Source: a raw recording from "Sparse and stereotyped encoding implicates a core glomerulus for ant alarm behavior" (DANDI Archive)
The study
The authors image living transgenic clonal raider ants (Ooceraea biroi) with GCaMP6s in olfactory sensory neurons, whose axons end in the glomeruli of the antennal lobe. They ask how alarm pheromones are represented across glomeruli and how alike this is between individuals.

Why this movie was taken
It is one of many recordings in which an ant receives one odour: an alarm pheromone, a general odorant or paraffin oil (negative control). Here a worker 97-104 days into adulthood gets the alarm pheromone 4-methyl-3-heptanol (48%) from 2.3 to 7.3 s. The same ant has another recording with this odour. Right antennal lobe; up is lateral, right is anterior, though the picture may be rotated or mirrored. Left: fluorescence, dim planes brightened. Right: largest dF/F among planes against the first two volumes, black 0% or less to white +166%; falls are not shown, and movement or depth drift can cause speckle, patches or bright edges. Both are maximum projections of 8 of 33 planes (35-140 µm deep, 15 µm apart), so depth is lost. Sideways shifts were corrected plane by plane; bleaching was not. 40 volumes, about 1.2 s apart, 0-47.18 s; 0.385 µm per pixel.

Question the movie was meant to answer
Does calcium signal in the antennal lobe change around the odour pulse, and if so where, when and for how long?

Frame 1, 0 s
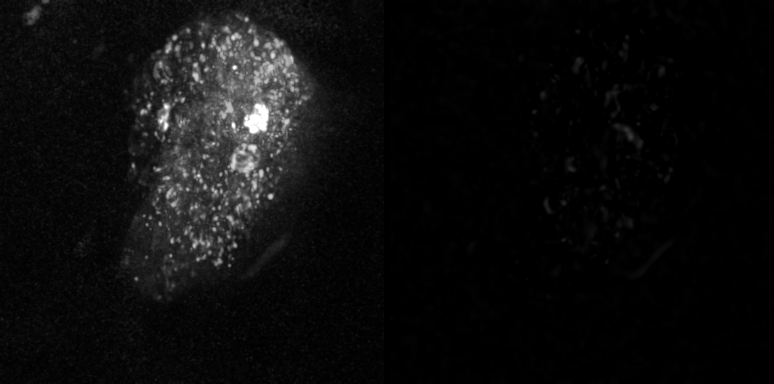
The antennal lobe is the ant's first olfactory relay. Sensory neurons in the antenna send axons into it, and in insects generally, axons whose neurons express the same receptor converge on shared glomeruli, where they synapse onto projection neurons and local interneurons. Clonal raider ants have about 500 glomeruli, reflecting a greatly expanded odorant-receptor family. GCaMP6s sits in the sensory neurons, so a rise would report calcium entering their axon terminals as spikes arrive, the trigger for transmitter release, rather than the output of the lobe. The experiment asks whether 4-methyl-3-heptanol, which alarms nestmates, recruits a few glomeruli or much of the lobe.

The odour is still 2.3 s away, and the lobe is at rest. Resting fluorescence fills the neuropil and marks its outline, with many small puncta, a few ring-like profiles and one very bright cluster. These static differences probably reflect unequal reporter expression, resting calcium or autofluorescent granules in this old worker, and brightness alone does not show firing. No glomerulus stands out in dF/F: only faint flecks and a short streak appear. This volume is part of its own baseline, so near-zero change is expected, and the flecks probably reflect slight tissue movement or noise.

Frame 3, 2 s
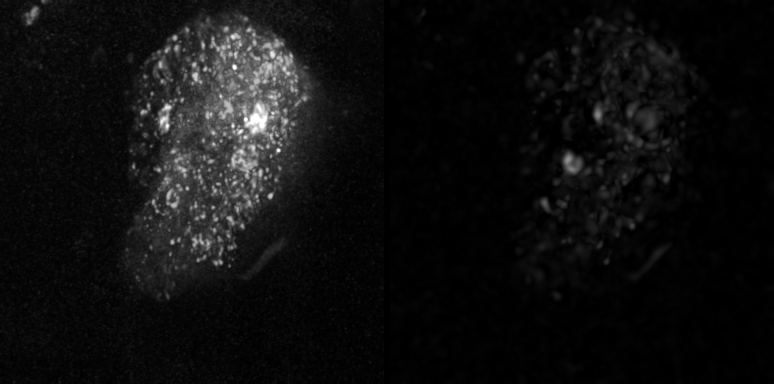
The lobe has probably shifted within the imaged planes, and a receptor-driven calcium response cannot yet be separated from that. The bright cluster loses its compact form, the ring-like profile beside it breaks up and another sharpens nearer the lobe's narrow end, while a streak outside the neuropil also brightens. Calcium entry into sensory terminals would not rearrange so many structures at once; a small depth movement would. The weak, edge-like dF/F now scattered through the lobe fits this, including the patch over the cluster. Movement need not have started now: the two baseline volumes already differ from each other about as much as either differs from this one, and dF/F is near zero in them because they define the baseline.

One compact, roughly glomerulus-sized ring is stronger, with a smaller spot nearby. They could mark axon terminals beginning to fire, since this volume falls about when the valve opens, but odour would have had little time to reach the antenna and GCaMP6s rises over a few hundred milliseconds. Persistence in the same places through the pulse would favour a true response.

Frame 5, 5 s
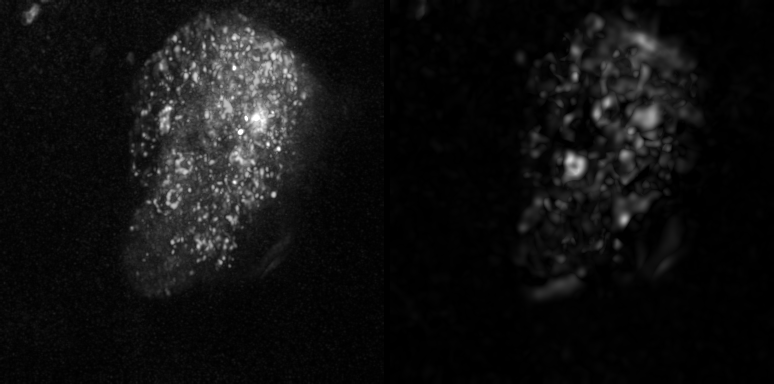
Sensory terminals may now be responding about 3 s into the pheromone pulse, but the lobe has moved again and calcium cannot be read cleanly from this volume. At about 4 s, with the valve already open for over a second, change was still weak: an arc brightened beside the bright cluster while the compact ring faded. By 5 s dF/F has risen across much of the lobe, along its broad-end rim, at its narrow tip and around the streak outside the neuropil. The cluster itself dims even as the patch over it strengthens, as expected if tissue slides between depth planes. The ant may be moving in reaction to the odour, though this is a guess.

The ring is now strongest, and a new focus appears near the lobe's border toward the narrow end. Both could be activated glomeruli. However, the ring appeared too early and dipped during odour, and persistence alone, which I suggested earlier as a test, would also follow a lasting displacement.

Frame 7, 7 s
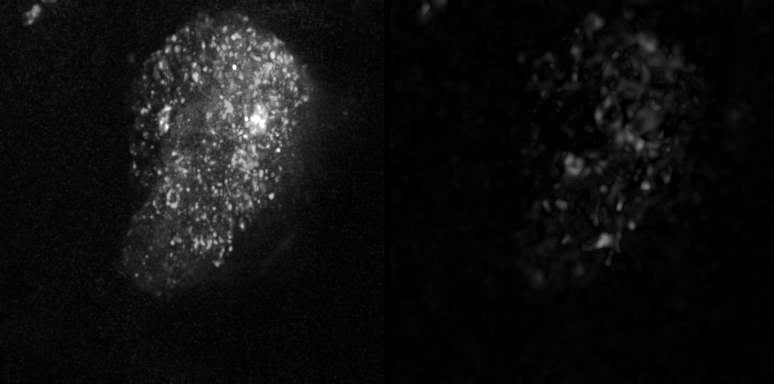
The lobe probably slides back toward its starting depth as the pheromone pulse ends, so most of the rise at 5 s now looks like displacement rather than broad recruitment of sensory neurons. At 6 s the lobe-wide rise held, with the ring and border focus still strong and extra spots near the bright cluster, although the streak outside the lobe had already faded. By 7 s dF/F drops by about half across the lobe, along with the rim signal, while the cluster becomes brighter and more compact again. Loss of odour drive as the valve closes could contribute, but calcium clearance and GCaMP6s decay would not by themselves restore the cluster. The fluorescence averaged over the lobe hardly rose at 5-6 s either, whereas broad recruitment of axon terminals should have brightened the lobe as a whole.

The border focus fades, and a different patch strengthens farther toward the narrow end. The ring and some signal around the cluster remain, weaker. They could be terminals whose calcium is still falling, but incomplete realignment would also leave them, so no glomerular response is secure yet.

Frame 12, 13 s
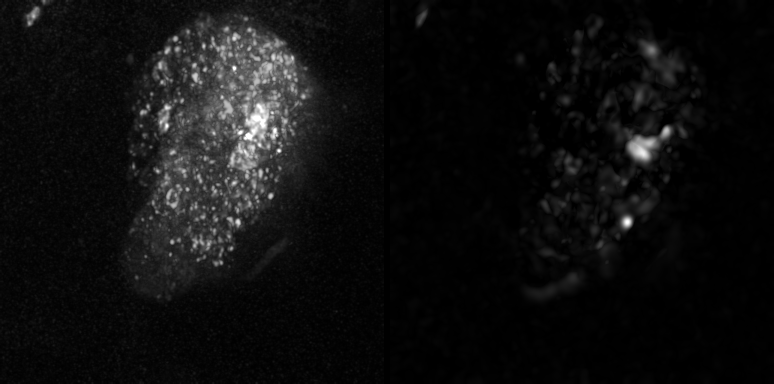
Sensory terminals in one or a few neighbouring glomeruli beside the bright cluster are probably gaining calcium, the first local response that movement does not easily explain. A compact patch with a short side arm strengthens there from about 55% at 8 s to about 110% at 13 s, and raw fluorescence at the same spot rises too. The ring and the signal over the cluster meanwhile rise and fall with the lobe, and an object outside it brightens at 11-12 s and fades by 13 s, so the patch does not follow movement. At 11 and 13 s the rest of the lobe closely resembles its arrangement at 2-4 s, when this spot stood at only about 20%. A depth shift should have brought back the earlier value.

Most of the growth follows valve closure at 7.3 s, but a lag is usual in this preparation: a related study treated the first five volumes as baseline and measured the peak at volumes 9-14 (PMC11265976). In this ant's other recording with the same odour, the same place brightens steeply from 7-8 s to 12 s. GCaMP6s decay cannot explain a continuing rise, so odour lingering around the antenna or prolonged sensory firing probably contributes.

The ring now looks mostly like displacement: it nearly vanishes at 8 s, returns strongly at 10 s and weakens again. The small border spot also disappears at 11 s and returns, so its brightness at 13 s is not convincing evidence of firing.

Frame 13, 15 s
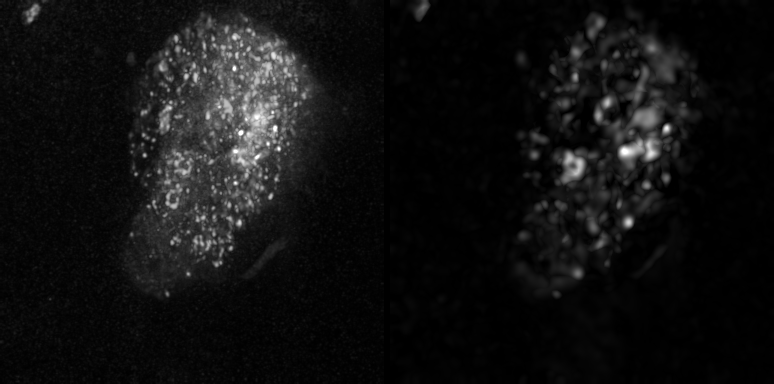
The lobe has probably shifted in depth again, nearly 8 s after the pheromone ended, but the local response beside the cluster survives it. The bright cluster breaks into separate points while the raw fluorescence shows fresh ring-like profiles, and dF/F rises in scattered spots, arcs and streaks across the lobe, with a faint rise in the streak outside it. A new wave of sensory firing is unlikely to remodel resting structures this way.

The patch keeps its place at about 90%, slightly lower than at 13 s, so raised calcium in its terminals remains the best reading. A second bright piece appears beside it, away from the side arm, roughly 8 µm from the patch's centre. This core jumps fivefold within the one volume in which the ring and the signal over the cluster also jump, so it is probably another structure brought in by the shift, rather than half of the responding glomerulus.

The ring returns strongly, as it did during the 5 s shift. In honeybees, many sensory axons end in a glomerulus's outer shell, so it may be a glomerulus sliding into the imaged plane rather than one being activated. The border spot persists but is weaker.

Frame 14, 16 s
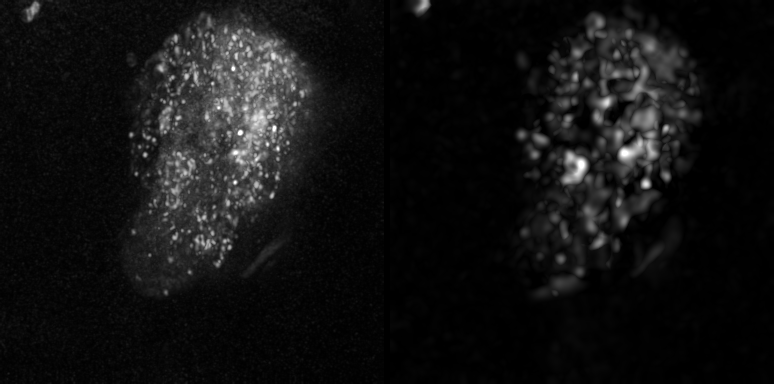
The lobe keeps moving in depth almost 9 s after the pheromone ended, and most of this new rise is better explained by displaced tissue than by sensory neurons firing again. The ring-like profiles in the raw fluorescence give way to finer puncta, while dF/F spreads over much of the lobe, along the narrow tip and into both objects outside it, much as at 5 s.

Near the broad end the rise forms a branching network around dark gaps. Activated glomeruli should brighten as compact units, so these lines are probably borders between glomeruli, where axons run, or places where dark tracheae lay at baseline; the frames cannot tell which.

The ring strengthens on one side, again with the movement. The patch beside the cluster hardly changes while the lobe-wide signal climbs by about a third, as terminals that still hold raised calcium would do. The border spot has largely gone, which argues against sustained firing there.

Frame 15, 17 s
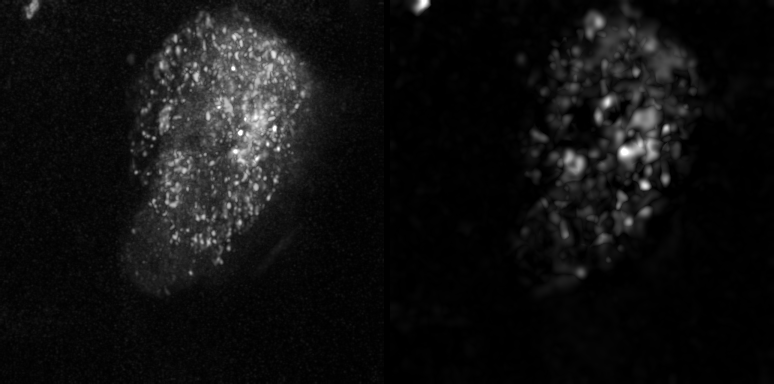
The lobe probably slides a little way back about 10 s after the pheromone ended, and part of the widespread rise at 16 s goes with it. The branching network near the broad end breaks up within one volume, while dF/F falls by about a sixth across the lobe, along the narrow tip and in the streak outside. GCaMP6s could lose some signal in that time, but falling terminal calcium would not dim a structure beyond the neuropil. The ring fades too, again following the movement.

The patch beside the bright cluster holds at about 90%, as it has since 15 s. Its terminals probably still contain raised calcium, perhaps because sensory neurons keep firing after the pulse or odour lingers at the antenna. The neighbouring core and the broad, rounded area over the cluster also stay strong, but both arrived with the shift at 15 s. A lasting offset could hold them up: the other object outside the lobe also stays bright, so the tissue has not realigned.

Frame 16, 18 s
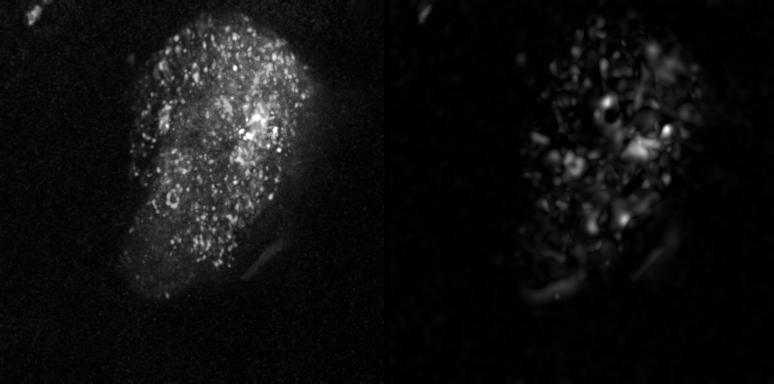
The lobe probably settles into yet another position about 11 s after the pheromone ended, nearer to the one it held at 13 s. The streak outside the neuropil brightens again in raw fluorescence as well as dF/F, and an edge-like band appears along the narrow tip, while the other outside object dims. These opposite changes suggest the tissue tilts or shifts between planes, which sensory firing would not produce.

The local response becomes clearer as the displaced structures leave. The core and the broad, rounded area over the cluster fall by about two-thirds in one volume, while the patch stays at about 94% and is seen again as a compact fan, with its side arm sharp. Terminals there probably still hold raised calcium more than 10 s after the odour.

The ring across the lobe from the cluster, the same one that first appeared at 2 s, dims with the lobe-wide signal. A depth offset therefore remains the better explanation for it.

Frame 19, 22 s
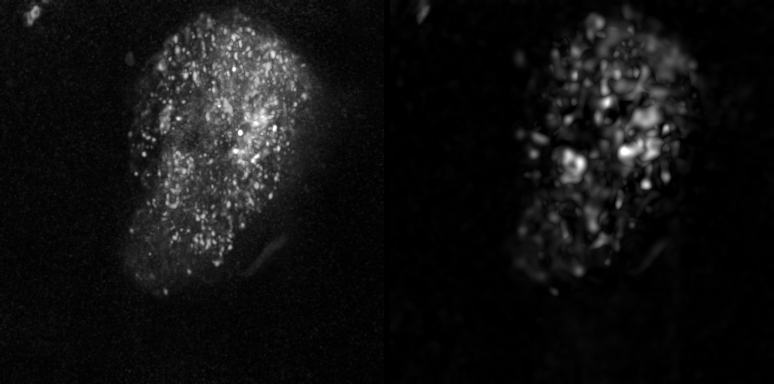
The lobe probably makes another excursion in depth, so the widespread rise at 22 s, almost 15 s after the pheromone ended, is unlikely to be a late wave of sensory firing. dF/F first falls across most of the lobe at 19 s, then rebuilds at 21 s and spreads by 22 s. As it peaks, the bright cluster breaks into points again, the edge-like band along the narrow tip gives way to mottled signal, and the border spot largely fades.

The core, the rounded area over the cluster, the lobed ring and a smaller ring near the broad end all weaken at 19 s and return with this cycle. Recurrence in the same places suggests the tissue is revisiting the depth it held at 16-17 s, rather than separate glomeruli firing together.

The patch between core and side arm does not follow the cycle. It stays between about 75 and 90%, including at 19 s, when the lobe again resembles its arrangement at 13 s. Terminal calcium there is probably still raised, though below its 13 s peak.

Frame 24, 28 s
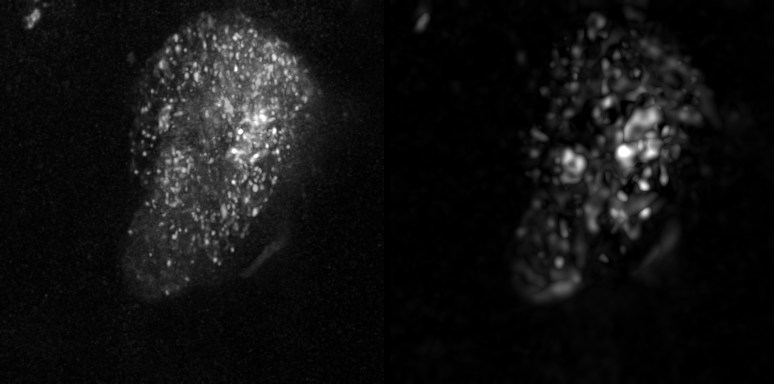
The lobe is probably jittering in depth between volumes, 15-20 s after the pheromone ended, and the core beside the bright cluster follows it. The core dims at 24 s, peaks at 25 s, drops at 27 s and is strong again at 28 s. Repeated bursts into one glomerulus could flicker like this, but in raw fluorescence the streak outside the neuropil nearly disappears at 24 and 27 s and returns at 25 and 28 s, in step with the core. The band along the narrow tip also reshapes from volume to volume.

The patch next to the core is far steadier, staying between about 75 and 90% throughout. That fits slowly clearing calcium in terminals that responded to the odour, although the lobe now lies well away from its baseline depth, so some of the signal may be displacement.

The broader rounded area over the cluster widens into an arch by 27-28 s, and the lobed ring keeps its place, shape and strength. Neither has a clear onset tied to the odour, and a lasting offset from the baseline depth would also keep them visible.

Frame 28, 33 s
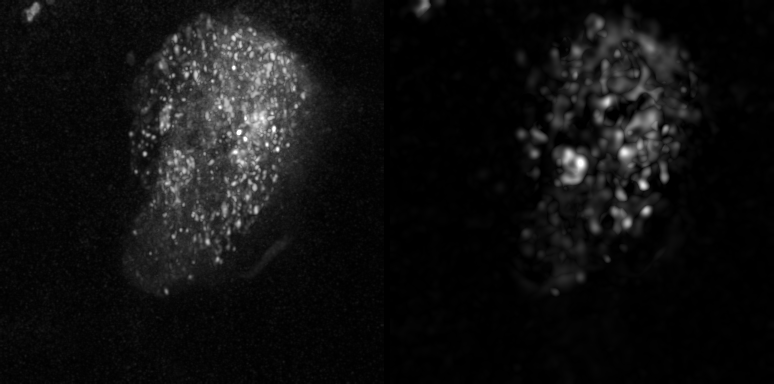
The lobe probably keeps shifting or tilting between depths 21-26 s after the pheromone ended, and the core and arch follow this rather than a shared decay of terminal calcium. The core is strong at 29 s, dims at 30 s, partly recovers at 31 s and is weaker again by 33 s. The band along the narrow tip does the same, and the streak outside the neuropil has almost gone from dF/F by 33 s. The arch also weakens at 30 and 33 s, so it is less steady than I judged at 28 s.

The patch that responded after the odour now slips from about 85% to 60%. Calcium may be clearing from its terminals, but with the lobe still displaced this decline cannot be read cleanly.

The lobed ring hardly changes in overall strength, and only its brightest part dips at 31 s. It has been nearly level since 22 s, while the lobe has stayed offset, so it probably marks the offset rather than firing.

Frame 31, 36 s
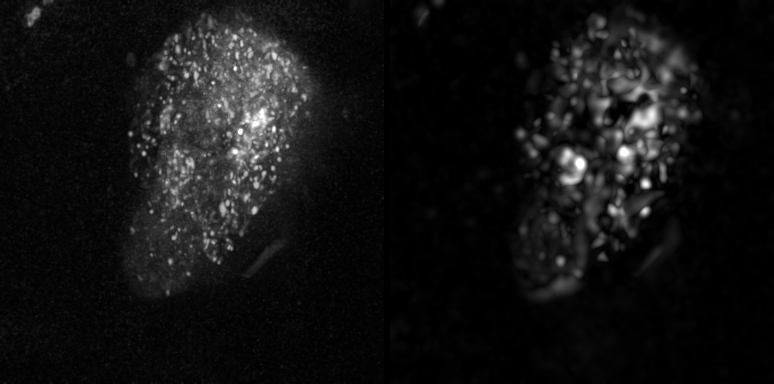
The lobe probably shifts to yet another depth 27-29 s after the pheromone ended, and this again explains the spreading signal better than late firing of sensory neurons. At 34 s the core beside the bright cluster dims. By 35 s it returns strongly, together with a rim around the narrow tip, smooth elongated bands at the tip's border with the rest of the lobe, and the streak outside the neuropil. These outlines look like tissue edges, perhaps axon bundles, tracheae or sheath, rather than glomeruli filling with calcium. The other outside object dims, brightens and dims again.

The bright cluster and the dF/F patch over it strengthen together at 36 s, as firing could produce, but displacement could too.

The lobed ring keeps its outline and strength, its side facing the core brightening as the core recovers. The patch that grew after the odour stays near 70%, unmoved by these swings; its terminals may still be clearing calcium, but the offset prevents a clean measure.

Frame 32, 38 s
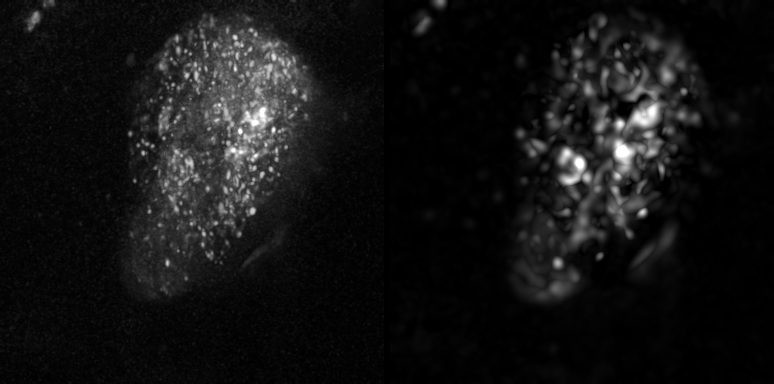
The lobe probably shifts in depth again about 31 s after the pheromone ended, so the new brightening is unlikely to be a late wave of sensory firing. Both objects outside the neuropil gain dF/F, while inside it a branching band appears between the core and the narrow tip. Its thin, forked shape suggests an axon bundle, a trachea or borders between glomeruli, because a glomerulus whose terminals fill with calcium should brighten as a compact unit. A small, sharp spot just tipward of the core vanishes in the same volume, too abruptly for a change in firing to be the simplest reading.

The core itself widens and brightens, again alongside the outside streak. Calcium could be rising in its terminals, but this pairing has recurred since 24 s and favours displacement.

The lobed ring barely changes through this shift. That alone does not support firing, because it nearly vanished whenever the lobe lay closer to its baseline depth, at 8, 11 and 13 s; a structure extending through depth would stay visible at all the present offsets.

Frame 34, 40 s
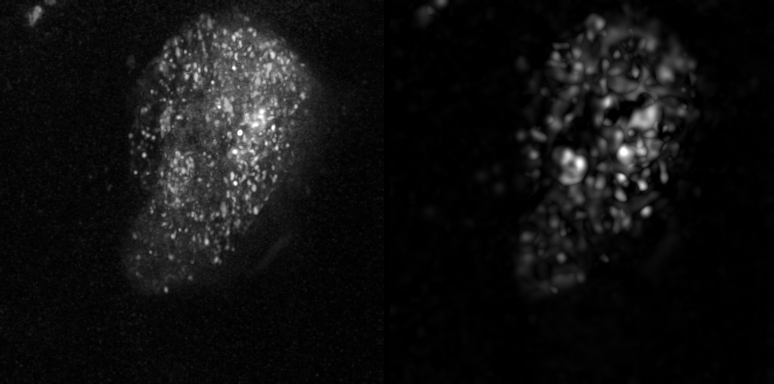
The lobe probably slides back toward a shallower offset from its baseline position 32-33 s after the pheromone ended, and most of the rise at 38 s goes with it. The branching band starts to break up at 39 s and is reduced to separate spots by 40 s. The rim around the narrow tip becomes mottled, and the streak outside the neuropil nearly disappears from dF/F. The core shrinks and dims by about a third, mostly at 39 s, as the streak begins to fade. Clearance of terminal calcium could dim glomeruli on this timescale, but not the streak.

The lobed ring stays in place, nearly unchanged, and is now among the strongest signals. In raw fluorescence, a rounded group of puncta stands out there. A glomerulus-sized structure held in the imaged planes by the offset would look like this. Firing there remains possible, though without a link to the odour.

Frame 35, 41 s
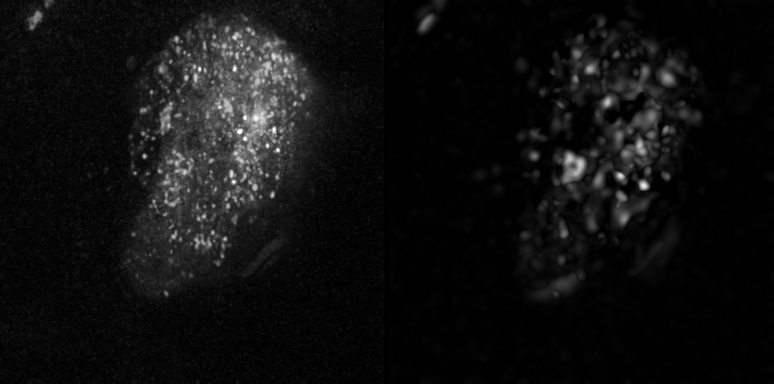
The lobe moves again about 34 s after the pheromone ended, and dF/F falls by about a third across it, so tissue displacement is probably easing rather than sensory drive changing. The return is not simple, because both objects outside the neuropil regain some dF/F, the streak also reappears in raw fluorescence, a smooth band forms along the narrow tip and a forked patch returns tipward of the core. The tissue may tilt as it shifts.

This time the core does not follow the streak: its brightest spot disappears and the broader patch over the bright cluster dims as the streak returns. The pairing I relied on earlier is therefore not strict. Falling terminal calcium could contribute, but so complete a loss in one volume, amid rearranged puncta, fits displacement better.

The lobed ring stays in place, slightly dimmer, its rim more even and its dark centre clearer. That fits a glomerulus's axon-rich shell seen at another depth; raised calcium there remains possible, but has no clear link to the odour.

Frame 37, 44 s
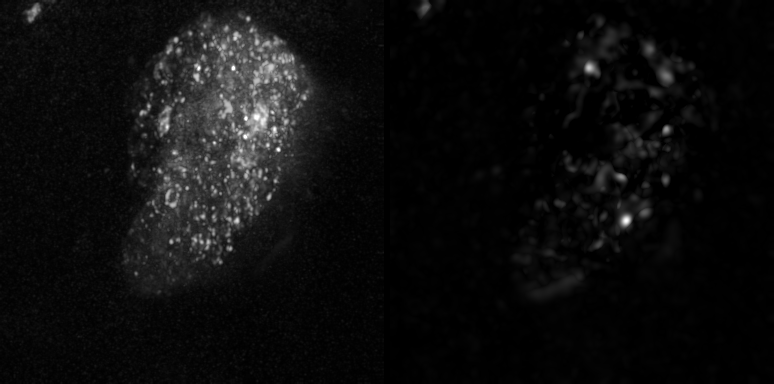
The lobe probably slides back toward its baseline depth about 35-36 s after the pheromone ended, and most of the apparent calcium signal goes with it. dF/F falls across the neuropil at 42 s and further by 44 s, while both objects outside it dim and the bright cluster stands out more compactly again. Terminal calcium could clear this fast, but clearance would not dim the streak outside the lobe.

The lobed ring weakens at 42 s and is reduced to faint fragments by 44 s, again following the lobe's position. The patch beside the cluster that grew after the odour also falls, to about a quarter. With the lobe now closer to its baseline depth, this is a fairer reading than those since 22 s, and it suggests that much of the raised terminal calcium seen at 13-19 s has cleared.

Two compact spots go against the general fall: one near the broad end stays bright, and the forked patch tipward of the core condenses into a sharp point where the border spot lay at 13 s. Late local firing could do this, but the band still present at the narrow tip shows that realignment is incomplete, and both appear far too late to link to the odour.

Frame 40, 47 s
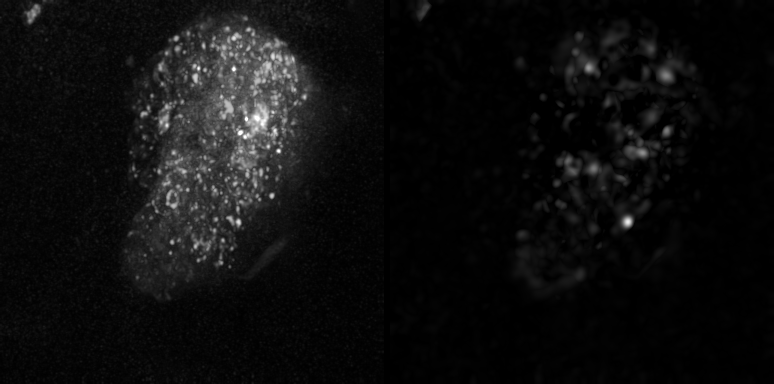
The lobe stays near its baseline depth but keeps jittering 37-40 s after the pheromone ended, and no new sensory response emerges. The sharp point tipward of the core is strong at 45 s, vanishes at 46 s and returns at 47 s, while the band at the narrow tip breaks up and partly returns with it. GCaMP6s could flicker with brief firing, but this pairing makes the late firing I allowed at 44 s less likely than displacement. A focus in mid-lobe also appears only at 46 s, and the lobed ring re-forms then and weakens.

Over the whole recording, the patch beside the bright cluster is the one probable odour response. At 46-47 s, with the rest of the lobe arranged much as at 13 and 18-19 s, the patch stands at about 40%, against 85-110% then and about 20% at 2-4 s. Terminal calcium there has therefore probably fallen by more than half without fully recovering, although a small remaining offset could account for the rest. Recruitment this local fits the sparse responses to this pheromone reported in other clonal raider ants (PMC11265976).

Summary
In the antennal lobe, sensory axons release transmitter within glomeruli, and GCaMP6s reports calcium entering their terminals. At 0 s the lobe is at rest, with many bright puncta, ring-like profiles and one bright cluster. The tissue moves repeatedly in depth. It already jitters between the two baseline volumes, and by 5-6 s dF/F has risen across much of the lobe while its overall fluorescence hardly changes. Most of this fades at 7 s as the cluster regains its form. A compact patch beside the cluster then grows in place from about 55% at 8 s to 110% at 13 s, mostly after the odour ends, and stays at 85-95% through 18-19 s. Widespread signal returns around 16 and 22 s and is strong until about 40 s, when resting structures are rearranged and objects outside the neuropil often brighten too. A lobed, glomerulus-sized ring, first seen at 2 s, comes and goes with these shifts and stays strong from 22 to 41 s. By 44-47 s the lobe is close to its starting depth and most signal has gone, with the patch near 40%. The widespread change was therefore probably displacement, with one probable local sensory response beneath it.

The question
Yes, probably in one place. Calcium rises in the patch beside the bright cluster, which may be one or a few glomeruli. The rise is clear by about 8 s, peaks near 13 s and has fallen by more than half by 44-47 s; its course between 22 and 42 s is blurred by the depth offset. Movement does not easily explain it: at 11 and 13 s the rest of the lobe closely resembles its arrangement at 2-4 s, when the patch was near 20%. In the same ant's other recording with this odour, the same place brightens from 7-8 s, peaks at 12-23 s and decays over the next 15-20 s. Another ant given this odour shows a compact rise with similar timing in a much steadier lobe. A delayed peak is also usual in this preparation (PMC11265976). The broad rises at 5, 16, 22 and 35-38 s are mainly movement. No other glomerulus has a secure odour-locked rise here, but movement could hide weaker ones, and no paraffin-oil recording was available for comparison.

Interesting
1. Calcium in the responding patch outlasts the 5 s pulse by more than 10 s. Odour may linger at the antenna, the sensory neurons may keep firing, or their terminals may clear calcium slowly. I am fairly confident of the long response, because it recurs in this ant's other recording, but not of its cause. Recording from the antenna during the same pulse, with the odour concentration measured at the ant, would separate these.

2. The lobe moves in depth throughout, including before the odour. The cause could be spontaneous or alarm-related motor activity. Another ant given the same odour stays much steadier, so the odour does not always provoke it. I am fairly sure of the movement, but not of its cause. Filming the body and comparing pheromone with paraffin-oil trials would test it.

3. The narrow tip holds far fewer bright puncta than the rest of the lobe throughout. Its glomeruli may receive axons with less reporter, or it may be mostly axon tract; in this old worker the puncta elsewhere may be autofluorescent granules. The contrast is clear but its cause is a guess. Anti-GFP staining and imaging of reporter-free ants of different ages would separate these.

